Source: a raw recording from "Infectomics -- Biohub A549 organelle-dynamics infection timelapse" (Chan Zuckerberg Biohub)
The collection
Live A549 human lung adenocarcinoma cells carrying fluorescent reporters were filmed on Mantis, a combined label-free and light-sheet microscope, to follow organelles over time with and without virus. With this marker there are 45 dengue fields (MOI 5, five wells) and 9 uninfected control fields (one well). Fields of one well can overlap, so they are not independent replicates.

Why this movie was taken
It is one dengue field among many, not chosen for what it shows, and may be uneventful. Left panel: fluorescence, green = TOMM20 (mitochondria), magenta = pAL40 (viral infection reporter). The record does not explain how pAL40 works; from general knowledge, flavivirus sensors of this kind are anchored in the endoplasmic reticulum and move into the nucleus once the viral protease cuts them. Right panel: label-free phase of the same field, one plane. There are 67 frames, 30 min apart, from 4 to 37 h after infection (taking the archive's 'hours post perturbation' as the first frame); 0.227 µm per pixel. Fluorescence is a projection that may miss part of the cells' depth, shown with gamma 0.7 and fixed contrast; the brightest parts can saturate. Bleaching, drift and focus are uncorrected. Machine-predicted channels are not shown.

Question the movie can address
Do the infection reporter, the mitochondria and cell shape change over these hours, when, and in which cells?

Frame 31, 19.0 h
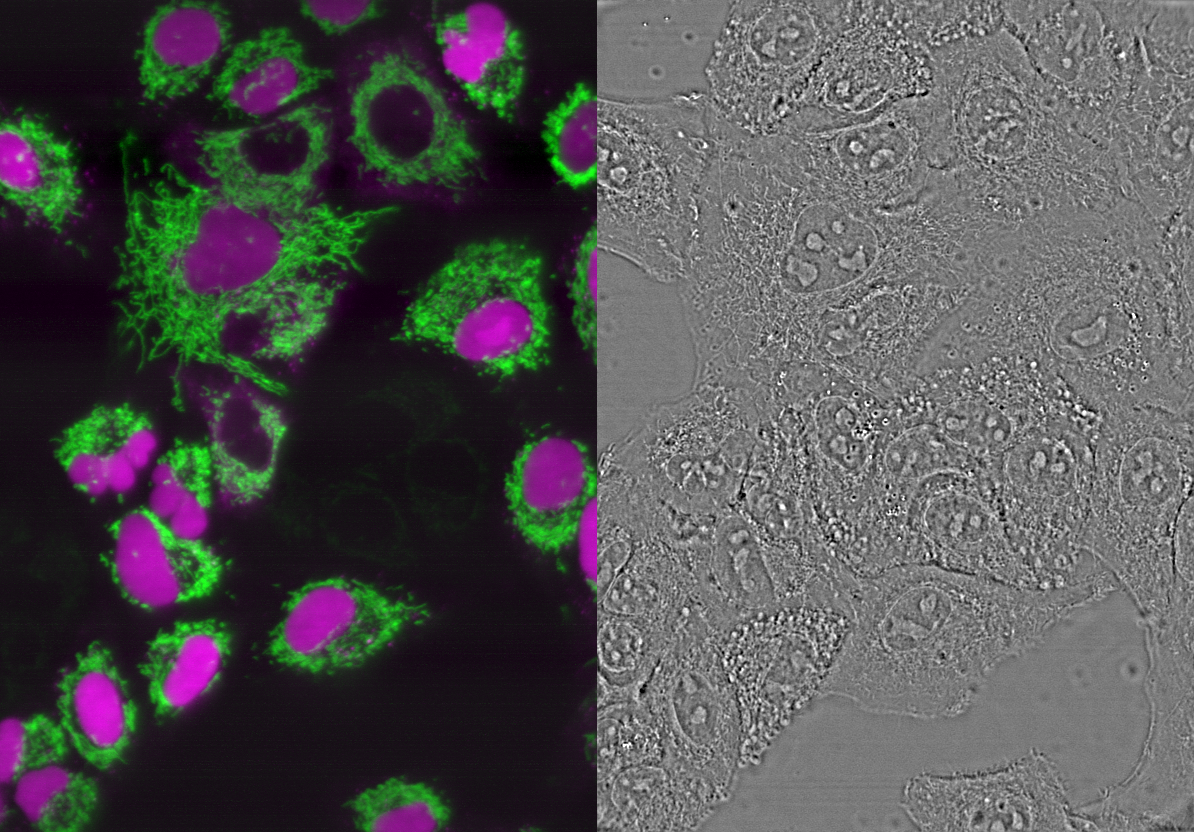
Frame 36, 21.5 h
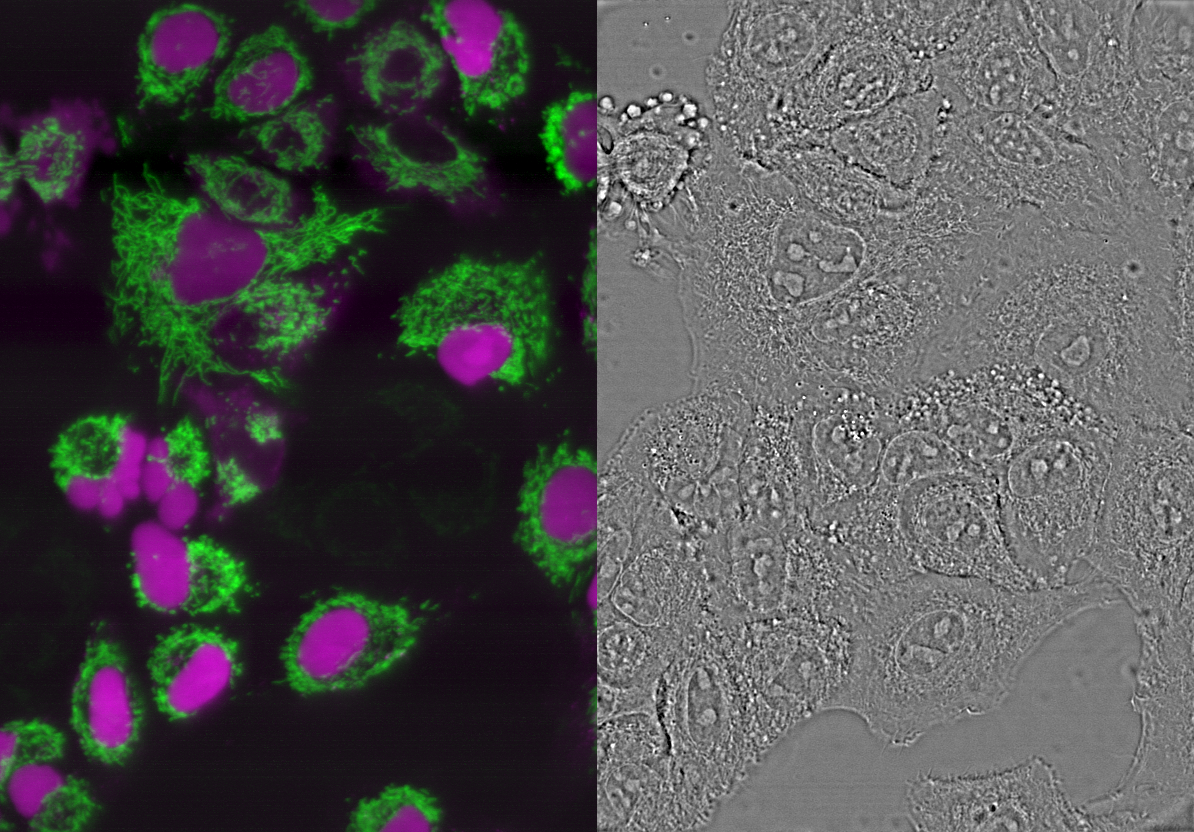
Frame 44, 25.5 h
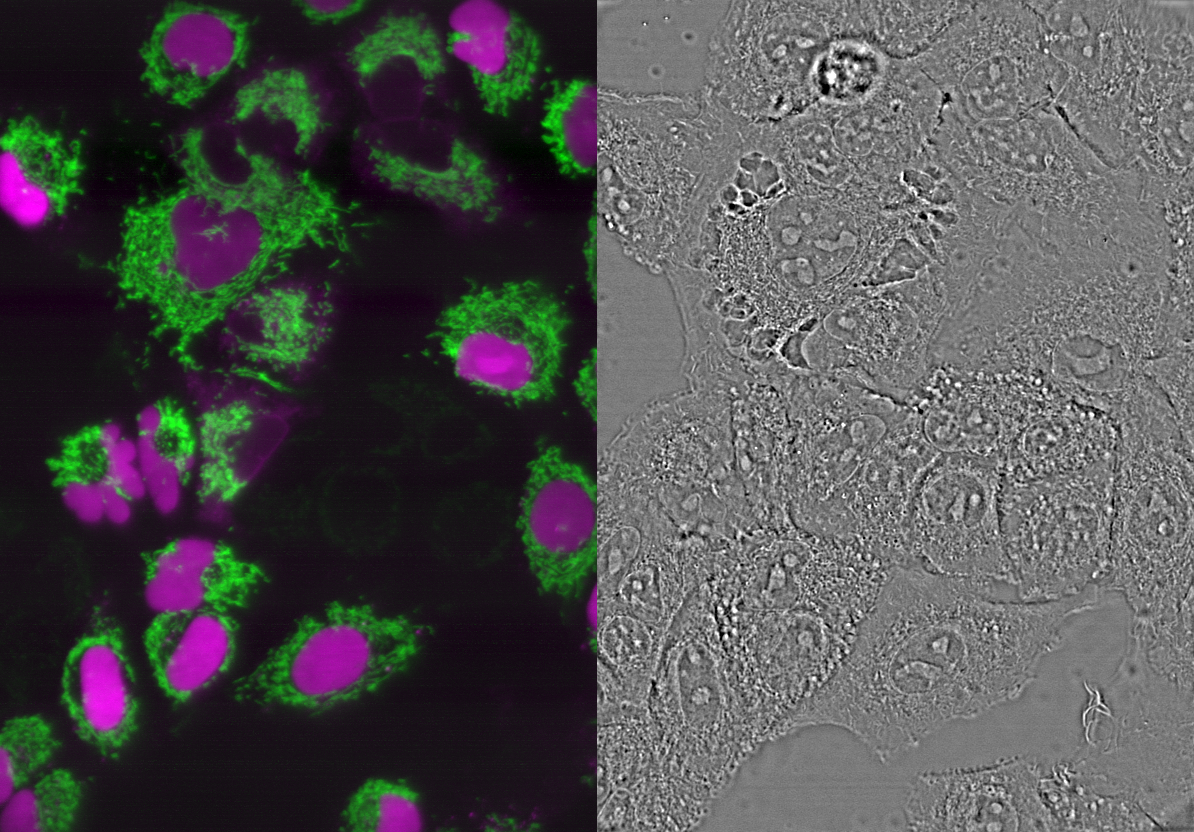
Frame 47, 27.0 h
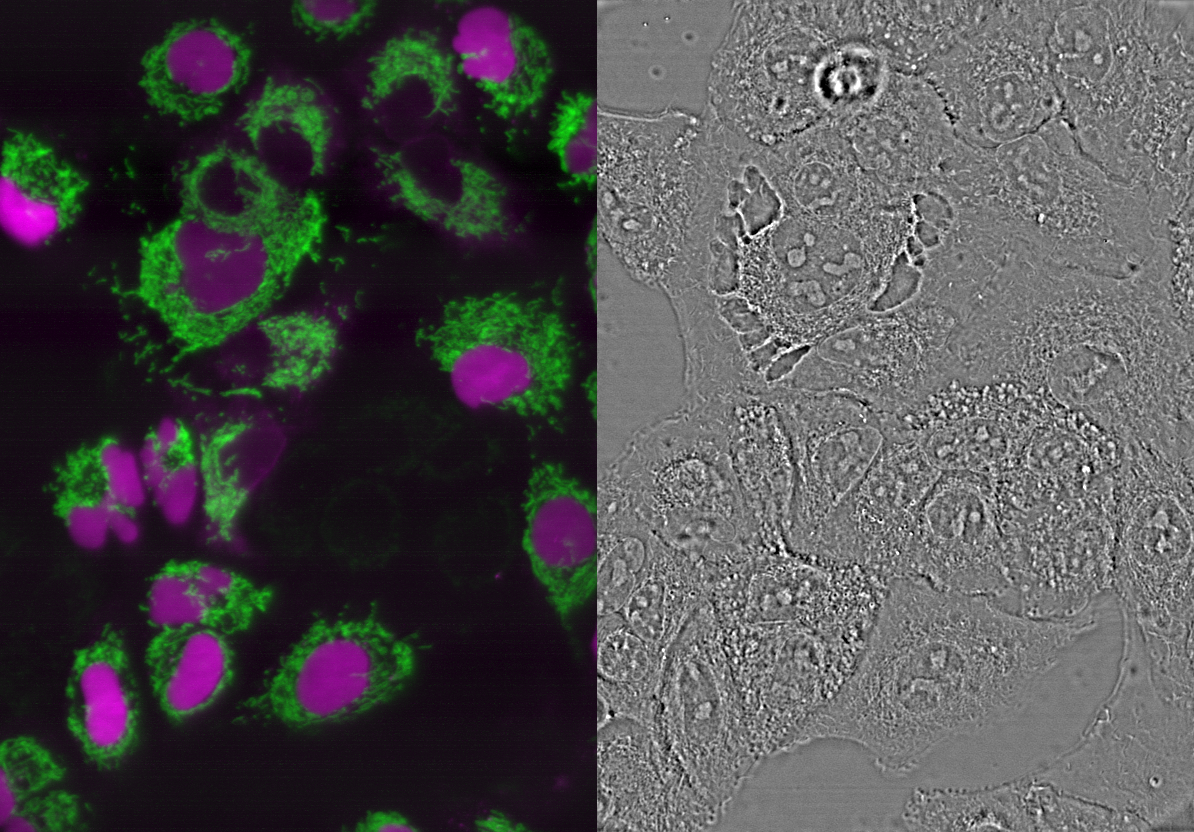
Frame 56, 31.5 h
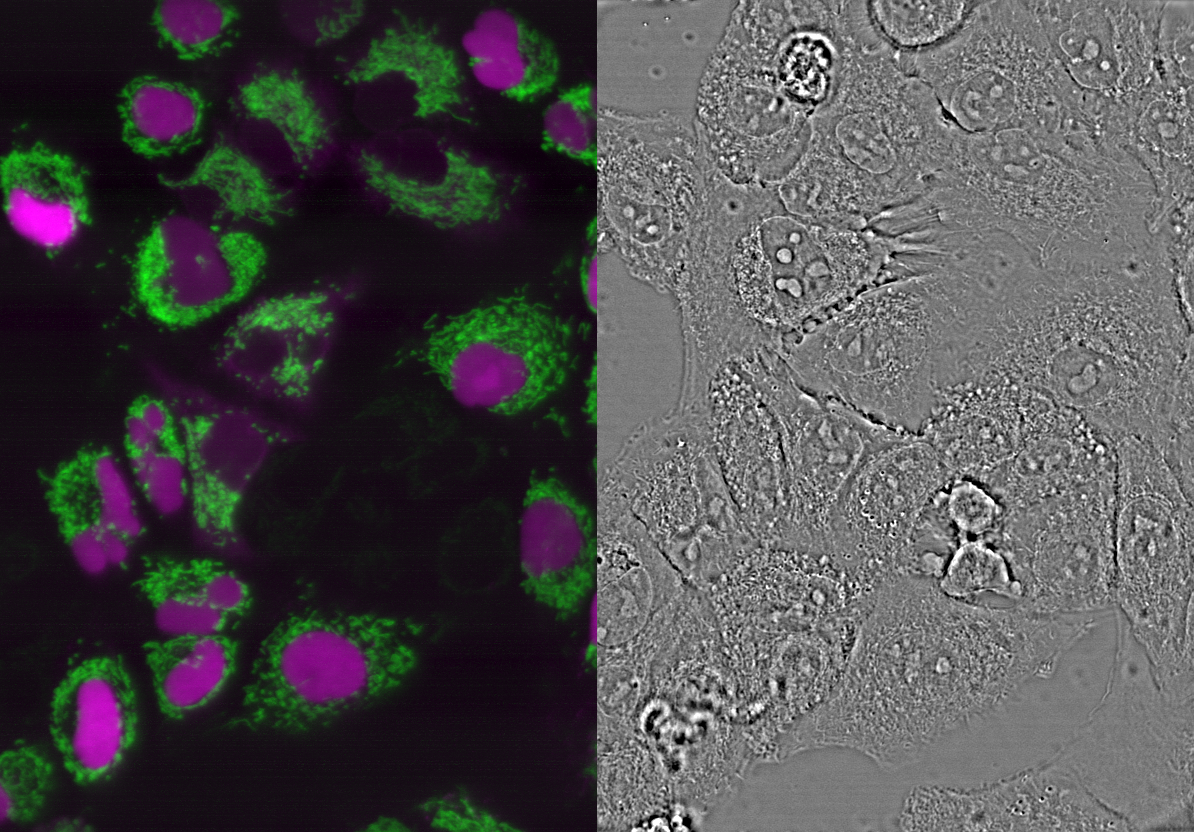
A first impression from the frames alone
Both sister nuclei re-form multilobed, with lobes around a mitochondrial shell that has a clear centre, and stay so for about 19 h. Seen: at 18 h both pAL40-positive nuclei are already lobed. By 19-24.5 h they show two or three lobes, and in the left sister mitochondria form a shell around a darker centre beside the cleft. Both cells flatten and survive to 37 h. Inference: chromosome missegregation could explain the lobes, but the shared geometry suggests something at the cell centre (centrosome/Golgi, or a virus-remodelled ER mass) indents the envelope. Related flaviviruses can reshape nuclei; a dengue role here is a guess.

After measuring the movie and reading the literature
Two sister nuclei become lobed after division
After one dengue-reporter-positive cell divided, both daughter nuclei became many-lobed over the next hours beside a mitochondria-poor zone; a similar lobed nucleus also exists in an uninfected field, so infection is not needed for the shape, although whether infection makes it commoner could not be tested.

What could not be tested comes first. There is no centrosome, Golgi, lamin or DNA marker, and lobing rates after mitosis could not be compared with uninfected cells, whose nuclei are dark and which all share one well. The cause is therefore inferred.

What is seen: one reporter-positive cell divided at about 17 h. Its nucleus had been smooth (solidity 0.96-0.98). At 18 h both daughter nuclei were only slightly irregular (0.92). The left then deepened into several lobes (0.82 at 19 h, about 0.7 by 28.5 h), the right to about 0.8 by 27 h, and both were still lobed at 37 h. One-plane phase shows the lobes and separate nucleoli, and the nuclei are lobed while apart, so projection overlap does not explain them. Projection could blur whether two lobes are joined or how closed the mitochondrial shell is. That shell is mostly open: its weakest sector exceeded the centre in 3 of 11 frames.

The nuclei became lobed rather than re-forming so. This makes missegregation alone less likely without excluding it. One infected neighbour lobed (0.82) and recovered (0.95) with no intervening mitosis.

Of 13 dengue divisions scored, both sisters fell below 0.85 in 1, the target; at least one reached 0.85 or less in 5. The paired outcome is thus rare and is not shown to be typical of infection.

In an uninfected field, one cell clearly has a flower-like nucleus around a reporter-rich centre ringed by mitochondria; two others look alike but may be multinucleate. So virus is not required for the geometry. In dengue well B4, a mitochondria-poor centre was present at 4.5 h beside a reporter-negative nucleus, and a daughter nucleus lobed before appreciable reporter entry. Against this reading, the control cell was already lobed at the start, no control division was seen to produce a lobed pair (12 events, poor visibility), and B4 cells had been exposed to virus.

My best explanation, at about 60%, is non-viral indentation beside the cell-centre region. Viral enhancement and mitotic error stay open at about 20% each.

The record says nothing on this. The nearest paper opened, PMC8699624, shows toroidal viroplasms beside bean-shaped nuclei in Zika infection and similar viroplasms in dengue. Lobulation after mitosis is known from YB-1 loss (PMC4350100). Only the live time course of one sister pair is left as new.

Next step: DNA or lamin with pericentrin and Golgi, scoring sisters 5 h after division in matched wells.

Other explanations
(1) Virus-driven or virus-enhanced, about 20%. For: DENV2 forms toroidal viroplasms like those of ZIKV, where nuclei become bean-shaped (PMC8699624); progressive post-mitotic lobing seen only in dengue wells here. Against: at least 1 uninfected cell has the same geometry; mature DENV viroplasms there appear at 48 h; most infected nuclei are smooth.
(2) Mitotic error or faulty envelope reassembly (YB-1-like, PMC4350100), about 20%. For: both sisters affected and slightly irregular as soon as they close (0.92). Against: shape worsens for hours; one neighbour lobed and recovered in interphase. Not testable: no DNA marker, 30 min sampling.
(3) Projection overlap or touching nuclei: rejected for the target; the sisters are lobed while separate (f30-31, f46-47, f50-67) and in one-plane phase.
(4) Dying cells: unlikely as cause, as lobing starts about 16 h before the left cell looks vacuolated.

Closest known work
Nearest: PMC8699624 (opened, passages read). ZIKV in SNB19 cells forms a toroidal ER viroplasm near centrosome and Golgi with a bean-like nucleus; DENV2 forms similar viroplasms more slowly. Same: nucleus indented beside a ring-like central mass. Differs: viral/ER markers there; here mitochondria, several lobes, live sister cells, and a similar static geometry uninfected. Left as new: only the live time course of one sister pair.
PMC4350100 (opened, passages read): YB-1 loss gives lobulated nuclei after mitosis through misplaced microtubules. Same: lobed after division. Differs: no virus, defect at telophase.
PMC10754076 (opened, passages read): flavivirus gathers ER into perinuclear compartments, independent of microtubules; nuclear lobing not in the passages read.
Not opened, openings only: PMC10766649 (SUN2 and flavivirus cytoskeleton), PMC7354628 (DENV NS2B3 and nucleoporins), PMC10822581 (toroidal nuclei as instability marker).

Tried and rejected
Dengue divisions scored (13 in three movies: main f12, f27; A3 f17, f19, f24, f25; B4 f14, f16, f20, f24, f26, f31, f36). Both sisters below 0.85: 1 of 13 (the target). By eye main f12 also looks irregular in both, but the sisters touch and when separate measured 0.94 and 0.87 (f24), which counts against it. At least one sister at or below 0.85: 5 of 13 (target; A3 f17 0.82, back to 0.92 by f31; A3 f24 0.85, later 0.91; B4 f14 0.67-0.73, the other 0.85-0.92; B4 f20 0.73-0.81). Mothers of A3 f24 and B4 f14 were already at 0.92. A mitochondria-poor centre was seen by eye in 3 of those 5 (not the A3 pair).
Division finding by loss of nuclear reporter and by phase gave many false hits, so montages were checked by hand; the list is not complete.
Control montages: no obvious multilobed pair in 12 events, some not divisions, most early; not counted as absence.
Population solidity is contaminated by touching nuclei and faint cells.

